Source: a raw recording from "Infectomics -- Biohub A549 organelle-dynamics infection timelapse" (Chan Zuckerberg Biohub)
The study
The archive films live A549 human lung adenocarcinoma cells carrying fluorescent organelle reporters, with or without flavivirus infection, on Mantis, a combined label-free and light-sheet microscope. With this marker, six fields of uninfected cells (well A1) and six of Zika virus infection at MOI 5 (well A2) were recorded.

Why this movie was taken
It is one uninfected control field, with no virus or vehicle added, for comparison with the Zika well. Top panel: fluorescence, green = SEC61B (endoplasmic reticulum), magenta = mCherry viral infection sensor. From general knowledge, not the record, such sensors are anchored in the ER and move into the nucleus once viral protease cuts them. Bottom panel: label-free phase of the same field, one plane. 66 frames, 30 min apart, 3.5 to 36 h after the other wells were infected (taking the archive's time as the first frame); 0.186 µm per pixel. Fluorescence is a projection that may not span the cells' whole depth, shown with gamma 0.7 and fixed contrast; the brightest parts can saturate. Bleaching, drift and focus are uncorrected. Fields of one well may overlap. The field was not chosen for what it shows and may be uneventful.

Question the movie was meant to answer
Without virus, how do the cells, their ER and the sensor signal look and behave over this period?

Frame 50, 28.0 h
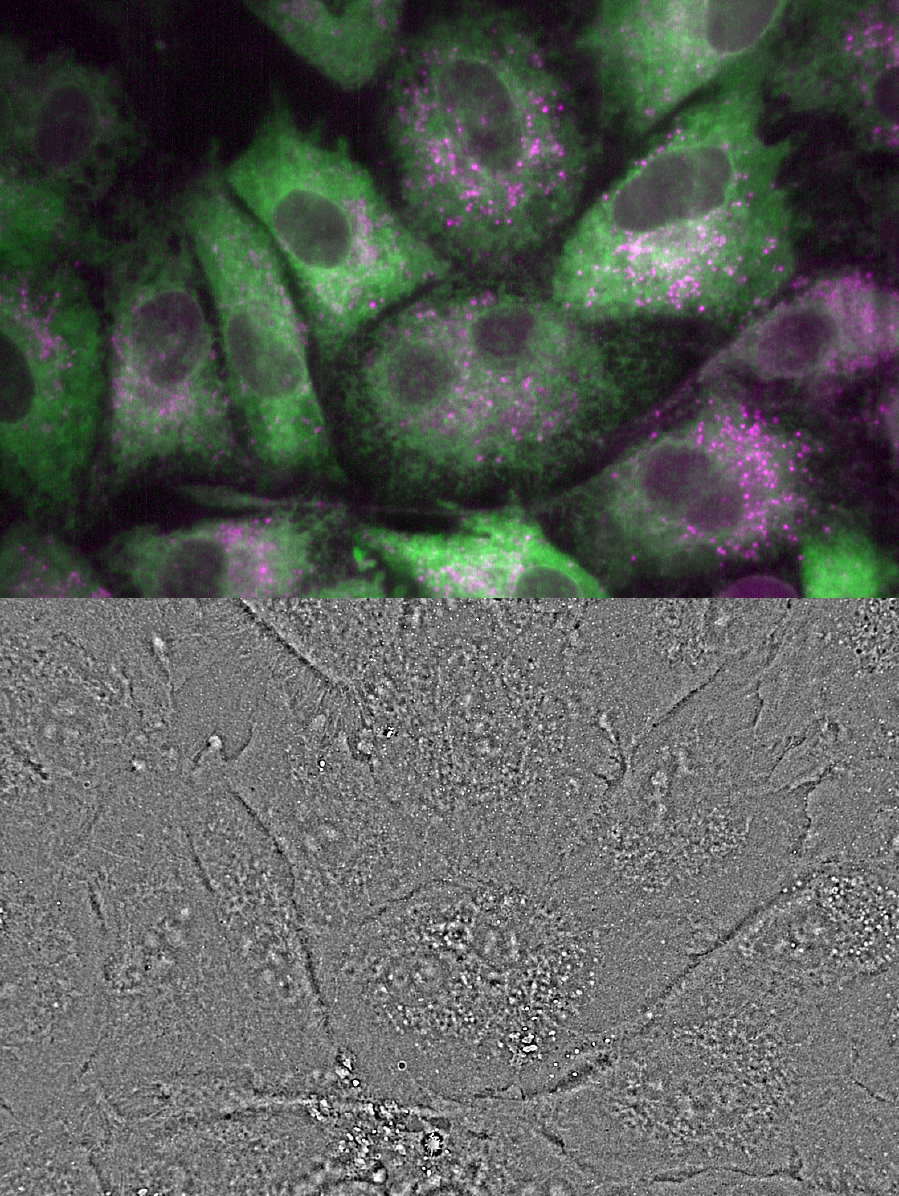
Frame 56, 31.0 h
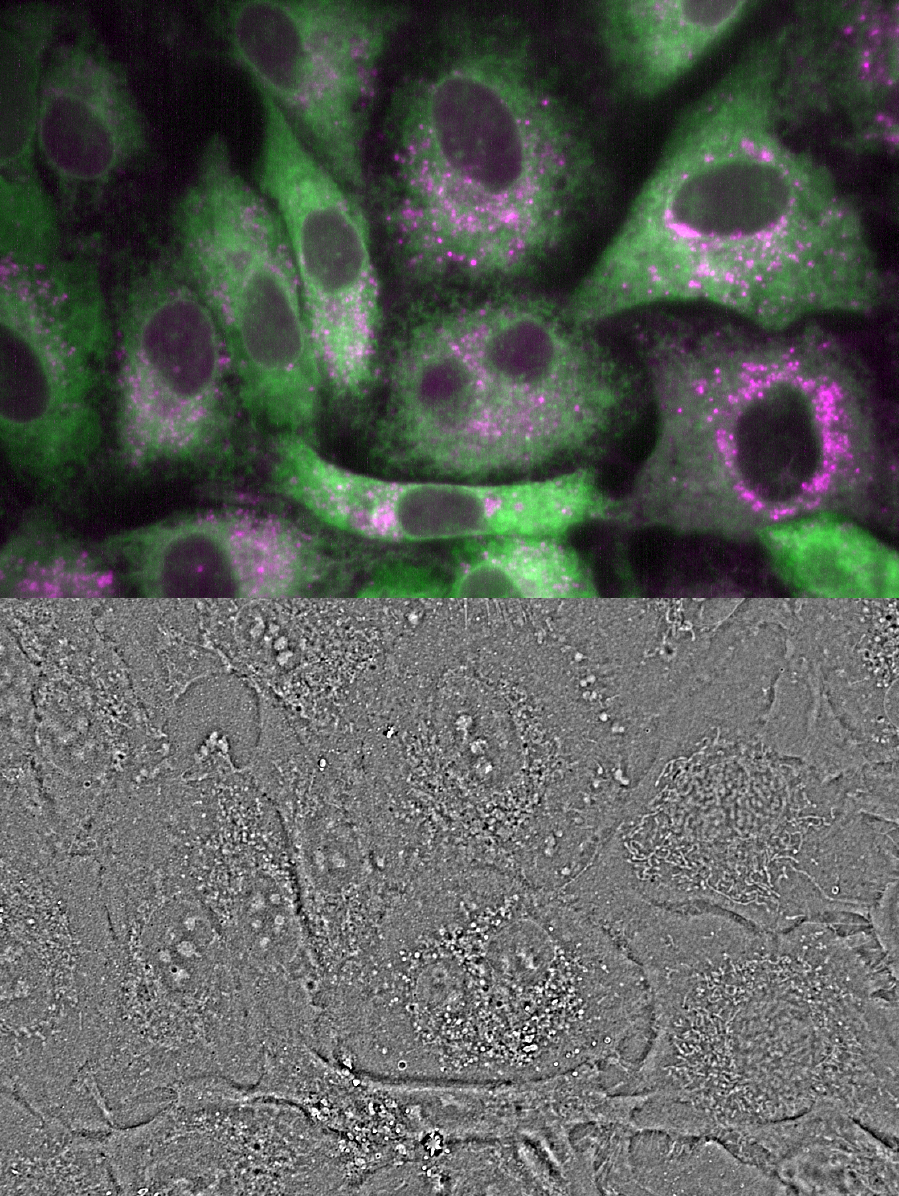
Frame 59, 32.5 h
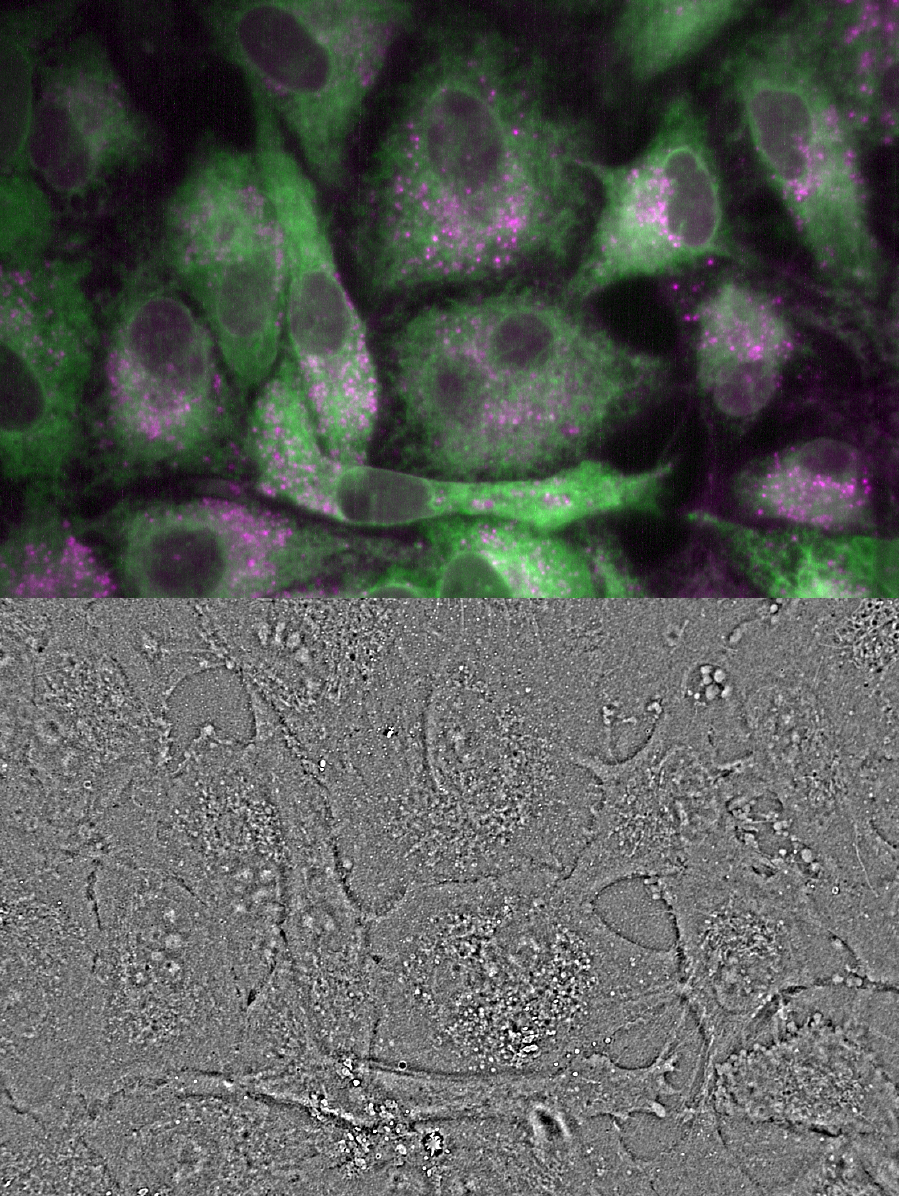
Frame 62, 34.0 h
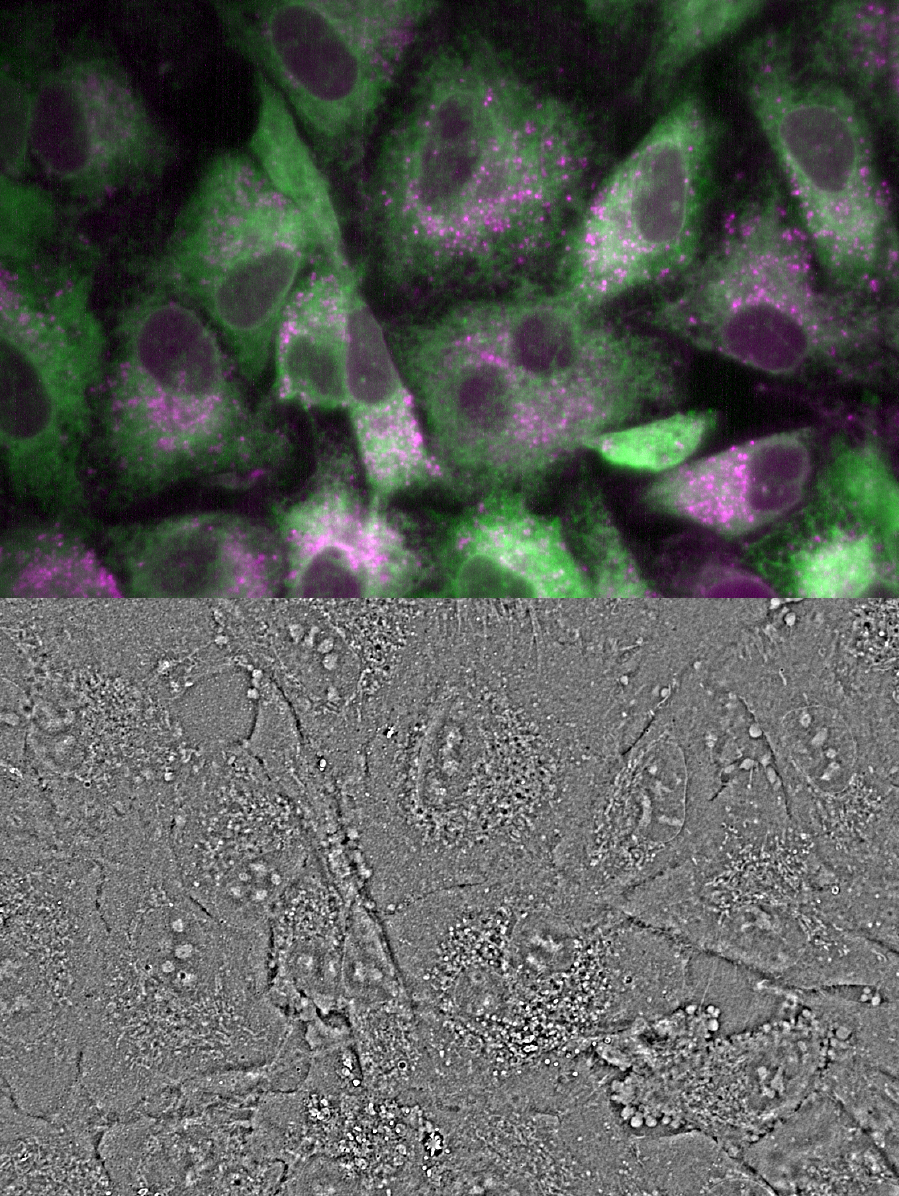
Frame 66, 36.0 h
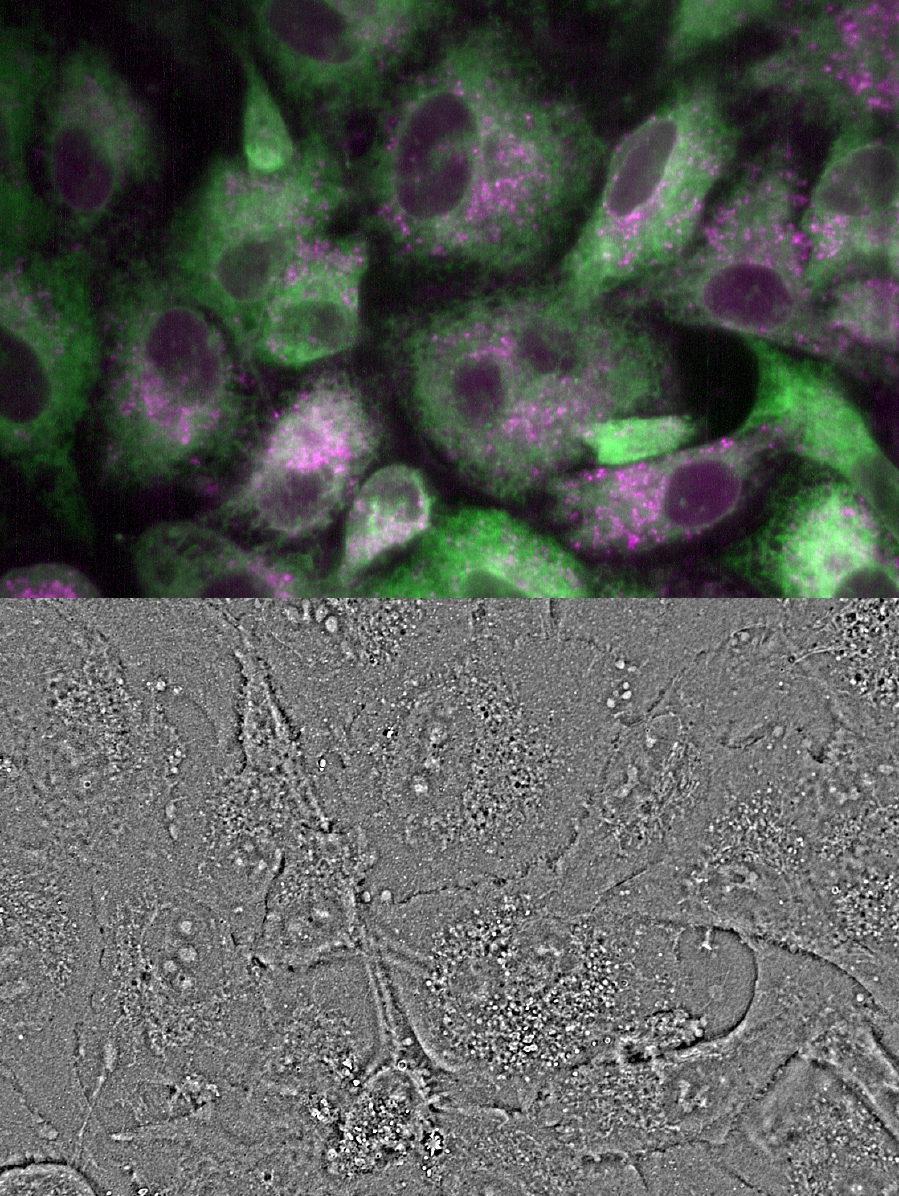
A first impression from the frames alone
Soluble nuclear sensor pool without virus, lost at mitotic entry and back within about an hour of division. Seen: diffuse sensor in this nucleus drops abruptly between 30.5 and 31.0 h while SEC61B over it stays low, so the earlier haze was not mainly out-of-focus cytoplasm. By 32.5 h both small daughter nuclei again hold diffuse sensor near the mother's earlier level. Known: an ER-anchored reporter should not be a soluble nuclear protein unless it is cut or truncated. Inference: basal proteolysis, or mCherry freed by ER turnover, supplies a nuclear pool. Rapid recovery would favour import through a retained localisation signal, although free mCherry is small enough to diffuse in. This limits use of weak nuclear signal as an infection call.

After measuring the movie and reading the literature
Virus sensor leaks into nuclei without virus
In an uninfected dividing cell, a red reporter meant to enter the nucleus only after viral infection was already weakly present there, disappeared from the nuclear area when the nucleus dissolved for division, and returned in both daughter nuclei within about an hour.

What is missing comes first: no blot, mutant sensor, FRAP or z-stack is available, so the source of the nuclear signal is untested.

The first reader said that an uninfected nucleus held diffuse sensor, lost it between frames 55 and 56, and that both daughters regained it. The pixels agree. Nuclear red falls from 0.130 to 0.056 in one 30-min step while SEC61B over it goes from 0.030 to 0.043 and the phase outline of the nucleus disappears. After removing red expected from overlying ER, the excess goes from 0.087 to about zero, or from 0.100 to 0.020 with a whole-nucleus mask. Both daughters have 65-85% of it at 32.5 h and all by 33.5 h. One reading does not fit: 0.055 at frame 57, in a rounded cell full of puncta.

Across three uninfected fields of one well, 4 of 4 corrected mitoses show a fall and 7 of 7 measured daughters a positive value; a fifth division was too ER-covered to use. These counts flatter the repeats. In the other three divisions SEC61B over the nucleus fell too. Two depend on a low correction factor and would show no excess with the factor of the named cell. The third has one weak daughter and an earlier frame already near the mitotic level. The named cell carries the argument.

Two sensor-negative nuclei are almost black in red, 0.011 and 0.014, beside three positive ones at 0.127-0.282, so the signal is very unlikely to be autofluorescence or bleed-through.

Could the display have made it? The projection does put ER light over nuclei: nuclear SEC61B is 0.42-0.52 of the ring, and this supplies part of the haze. It does not explain red halving as green rises. Gamma was undone; no frame-wide brightness or focus change accompanies the drop.

So a soluble nuclear mCherry pool is likely (85%). Near-complete loss favours a nucleus-concentrated species (55%) over freely diffusing mCherry (30%), but chromosome and spindle exclusion weaken this, cytosolic gain was inconclusive, and 30-min sampling says nothing about import against diffusion. Host proteolysis is one source among several.

The nearest paper opened, PMC9640912, reports no translocation in mock cells; PMC11203561 attributes some resting nuclear background to out-of-focus light. Neither passage set uses division as a test. Dispersal and return at division is textbook biology, so this is a new case of a known kind. The practical point is modest: weak nuclear red in this dataset is not by itself an infection call. A threshold was not established.

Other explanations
1. Overlying ER, puncta or out-of-focus light in the projection (8% as main cause). For: nuclear SEC61B is 0.42-0.52 of the ring, nuclear and ring red correlate at 0.50-0.98 in uninfected fields, and three of the four corrected mitoses lose SEC61B over the nucleus together with red. Against: in the named mother SEC61B rose while red more than halved, with puncta still around the area by eye.
2. mCherry without nuclear signal, diffusing in (30%). For: small enough; 30-min sampling cannot separate diffusion from import; chromosomes and spindle may exclude it. Against: excess vanishes rather than evening out in the named cell.
3. Sensor on the inner nuclear membrane (4%). A faint rim is visible by eye, but the nuclear face is evenly filled.
4. Autofluorescence or bleed-through (2%). Against: two sensor-negative nuclei are nearly black.
5. Unnoticed infection of the control well (1%). Against: by eye no bright nuclei with ER clumps in the 3 uninfected fields viewed, unlike the 2 Zika fields.

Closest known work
Nearest: PMC9640912 (opened, passages read). FlavER, an ER-anchored FP-NLS flavivirus sensor filmed live. Same sensor class. Mock cells are said to show no translocation and no increase in nuclear signal; a constant basal pool and mitosis are not discussed in the passages read. Fig. 7C plots nuclear reporter/ER ratio in mock cells and may show a baseline (not seen).
PMC11203561 (opened, passages read): ER-to-nucleus mNeonGreen-NLS sensor; no cleavage without protease, and confocal is said to lower the background nuclear fluorescence of resting cells by suppressing out-of-focus light. That is rival 1.
PMC12336820 (opened, passages read): later FlavER variants; no basal pool or mitosis in those passages.
PMC13399571 (opened, passages read): mCherry without a known NLS accumulates in HeLa nuclei, through pores or linked to autolysosomes. Not ER-anchored, no mitotic test.
PMC5697845 (not opened, abstract): Cre-NLS held outside the nucleus until dengue protease acts.
Left as new: only the use of mitosis to separate a basal nuclear sensor pool from overlying ER, in this cell line and sensor. Dispersal and return of nuclear proteins at division is established cell biology.

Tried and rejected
- ER-correction weakness: in a check k is a 25th percentile, which biases excess upward. For M4 (other4) and M5 (other2), k was 0.26-0.43; at k = 0.8, as in the named cell, their pre-mitotic excess would be negative (arithmetic on a check values). They are consistent repeats, not independent proof. SEC61B at the spot fell 0.208 to 0.124 and 0.100 to 0.024.
- M3 (main field): 0.040 at frame 31, 0.017 and 0.011 in mitosis; daughters 0.066-0.072 and 0.032 to 0.021. The second daughter stays below the mother, and an earlier disc at frame 30 (red 0.047, green 0.038) gives only about 0.02, close to the mitotic value. Weak support.
- M2 (main field): dense ER over the nucleus; raw red 0.127, 0.034, then 0.133-0.155, with SEC61B also falling and returning. Not counted.
- M4: only one of two daughters measurable.
- First disc positions for extra mitoses were partly off nucleus and were re-placed.
- Daughter masks ran outside nuclei, so pool conservation was not assessed.
- Cytosolic gain at breakdown: inconclusive.
- Automatic uninfected/Zika comparison: missed bright Zika nuclei, not used for contrast. Hand discs: 0.251 and 0.274 in two Zika nuclei, 0.403 with green overlap, 0.040 in one disc whose position was not verified. Three Zika discs are too few for a threshold.
- No consistent rise of nuclear red with time in the main field (median 0.127 in all three windows).

